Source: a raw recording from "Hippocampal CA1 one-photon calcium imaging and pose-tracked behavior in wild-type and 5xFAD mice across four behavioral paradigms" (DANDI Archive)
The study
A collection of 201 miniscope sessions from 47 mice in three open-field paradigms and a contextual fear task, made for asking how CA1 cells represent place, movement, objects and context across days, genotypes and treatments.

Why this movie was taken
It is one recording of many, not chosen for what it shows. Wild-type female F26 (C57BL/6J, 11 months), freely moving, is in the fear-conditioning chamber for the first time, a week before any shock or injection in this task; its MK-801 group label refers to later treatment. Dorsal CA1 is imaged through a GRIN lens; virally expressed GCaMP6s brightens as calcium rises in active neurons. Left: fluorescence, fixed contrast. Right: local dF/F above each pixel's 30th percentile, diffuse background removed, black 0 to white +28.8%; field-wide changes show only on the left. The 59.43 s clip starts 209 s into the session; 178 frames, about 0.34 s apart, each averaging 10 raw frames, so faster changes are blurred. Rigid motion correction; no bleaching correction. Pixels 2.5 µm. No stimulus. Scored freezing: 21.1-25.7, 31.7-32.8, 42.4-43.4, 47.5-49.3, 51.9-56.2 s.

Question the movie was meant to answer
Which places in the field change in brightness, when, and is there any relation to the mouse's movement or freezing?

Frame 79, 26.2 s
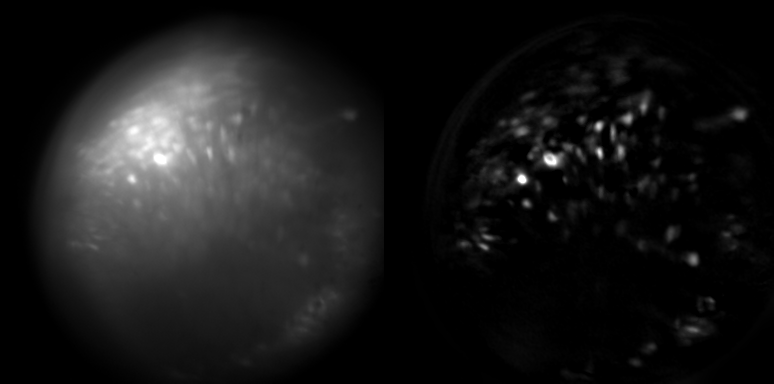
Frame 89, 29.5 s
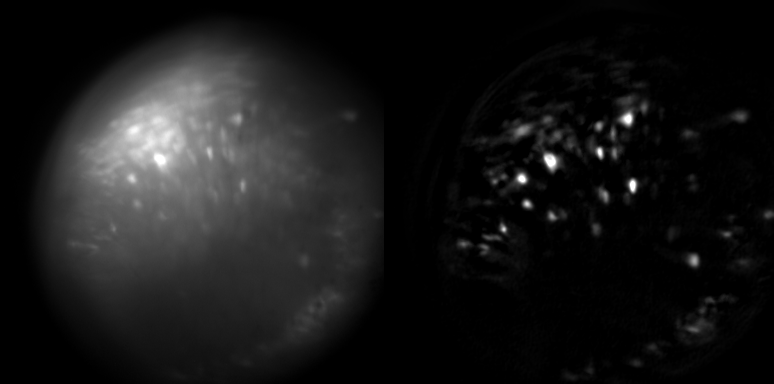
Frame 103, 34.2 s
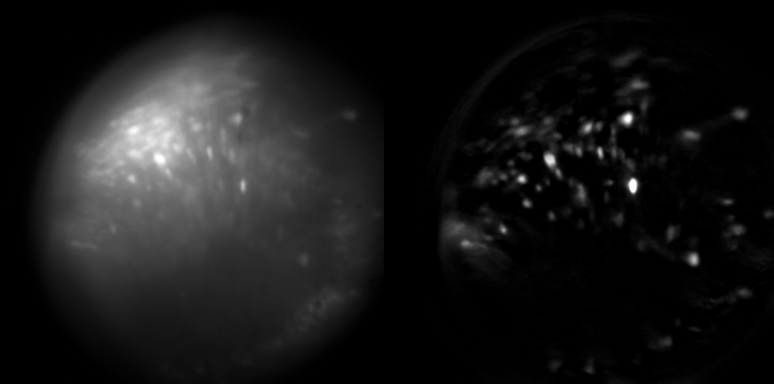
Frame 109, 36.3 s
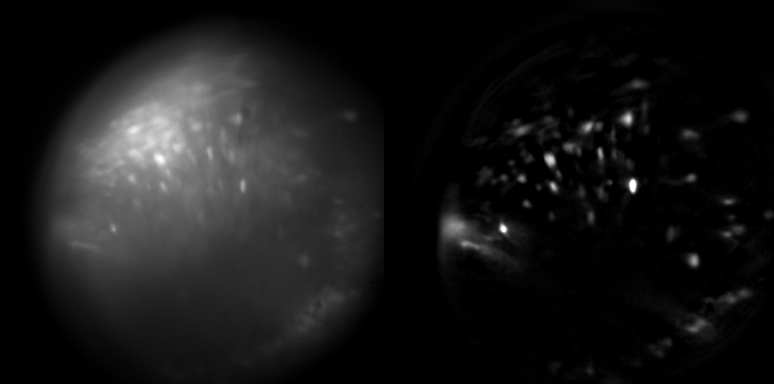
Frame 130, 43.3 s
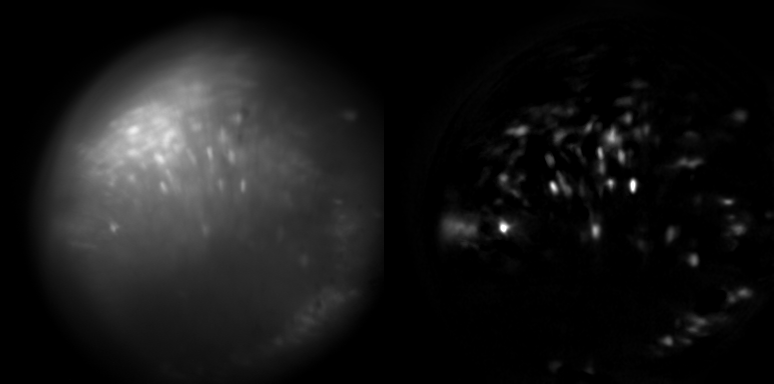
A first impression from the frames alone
A branched signal and its partner soma rise together six times, always in or within a frame of scored immobility. Seen in the frames and notes: joint rises at about 22.8, 24.8, 31.6, 43, 49 and 55 s cover all five scored bouts, with none noted outside them and the lens-rim arc weak each time. Scored bouts fill only about 13 of 59 s. Known: a minority of CA1 cells fire preferentially during immobility, and some interneurons and pyramidal cells follow ripples or mark the place of a pause. Inference: this may be an immobility-active cell imaged with its dendrites, in a mouse that has had no shock here. Caution: the pair was chosen after the fact from many sources, and two events share one bout.

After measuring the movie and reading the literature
Paired flashes during pauses: six of six, unproven
In one minute from one mouse never shocked in this task, an oval cell body and a branched structure about 80 µm away lit up together six times out of six while the animal was scored as motionless or within a third of a second of it, but this is too few events to tell a stillness signal from a favourite stopping place or luck.

What could not be tested comes first. The clip has no position, covers one of five minutes, and averages ten raw frames, so place coding, behaviour elsewhere in the session and exact onset times are all open. And the stricter versions of the test that could be run came out against the claim.

The observation itself holds. A branched patch bordering the dark zone and an oval soma about 82 µm away brighten together in six of six events, at 22.8, 24.85, 31.6, 42.6, 49.0 and 55.1 s. A detector run on each separately gave the same frames and no others, and amplitudes covary (r=0.94). The display could not have made this: the rises are in the unthresholded left panel as well as the dF/F panel, shifts are under 0.15 px, and neighbours behave differently. One neuron with soma and branches near focus is the simplest inference, but no bridge is visible, the view is a projection, and a second neuron's process crosses the same patch.

All six steepest rises lie in scored freezing, covering five of five bouts, and in six of the seven lowest-motion 2-s bins. Allowing for choosing the best source, shuffling the whole clip gives p of 0.010-0.017. But the pair and freezing are both absent in the active first 20 s. Within the remaining time p is 0.012-0.021, rising to 0.13 if events within 5 s are merged, and to 0.25 if onsets are taken at the first rising frame, when one event starts before its bout and the count is 5 of 6. Averaging into 0.34 s frames matters here: sliding events by one frame also leaves five of six. Excerpting matters more: a different minute could look different. Delays from bout start run from about 0 to 3.7 s, so this is not a stopping response, and the population hardly changes (3.9 against 3.4 events per minute per source).

It repeated in 0 of 5 other movies, including the same mouse two weeks later, though these hold little freezing and cross-session alignment is rough.

I put genuine state tuning at about 35%, chance at 40%, a place cell at 22% and artefact at 3%. Cells of CA1 that fire more in immobility are known: about half of place cells in active immobility (PMC13400744), place-specific ripple firing (PMC11888600), and VIP long-range interneurons (PMC6261953). What remains new is only the example. The dataset's full traces, tracked position and selectivity tables would settle it.

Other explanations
Timing: (1) Chance or slow drift after wide post-hoc choice, about 40%. For: fragile p values, shared silence before 20 s, 0/5 replication, and the reader chose among more than the sources I tested. Against: 6/6 and p 0.010-0.017 in the whole clip. (2) Place cell whose field covers where the mouse stops, about 22%. For: mice rest in favoured corners and CA1 keeps place in immobility (PMC11888600). Against: nothing; position is absent. (3) Motion, focus or registration, about 3%. Against: shifts under 0.15 px, neighbours unaffected, calcium-like decay. With state tuning at 35% these sum to 100%. 
Identity: two coupled or jointly recruited cells, about 20%; for: no bridge, 82 µm apart; against: same frame and amplitude in 6/6 events. Star-shaped astrocyte, under 5%; against: rise in one or two frames in step with a soma. An immobility-active interneuron, such as the VIP long-range cells of PMC6261953, is a possible subtype of the state-tuned reading; no marker here.

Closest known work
Nearest: PMC13400744 (opened in passages): about half of CA1 place cells raise in-field firing in active immobility, head-fixed mice; same = CA1 firing raised in immobility; differs = electrophysiology, place and arousal measured. PMC11888600 (opened in passages): CA1 ripple spiking in waking immobility encodes position; differs = place and ripples recorded. PMC6261953 (opened in passages): VIP long-range CA1 cells have larger calcium signals in immobility (100% v 30% dF/F); differs = identified class, head-fixed, two-photon. PMC6428725 (opened in passages): CA1 interneuron soma and dendrite calcium across locomotion and immobility. PMC6608968 (abstract only): CA1 neurons more active in a trace period with high freezing, after conditioning. Left as new: only the example itself, a soma and branches seen together by miniscope during pauses in a mouse with no shock in this task.

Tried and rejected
Right-panel decay difference (1.2-1.4 v 4-5 s) as a dendrite-soma difference: rejected, left-panel half-decays overlap (1.3-2.4 s both). The (259,303) soma as partner: different onsets. Population-wide activation in freezing: 3.9 v 3.4 events/min/source. Freezing-onset response: delays about 0-3.7 s. Larger ensemble: (155,232) and (228,348) share only 3 of 6 onsets. First post-20 s p of 0.0085: replaced by 0.012-0.021, and by 0.13 and 0.25 under stricter definitions.

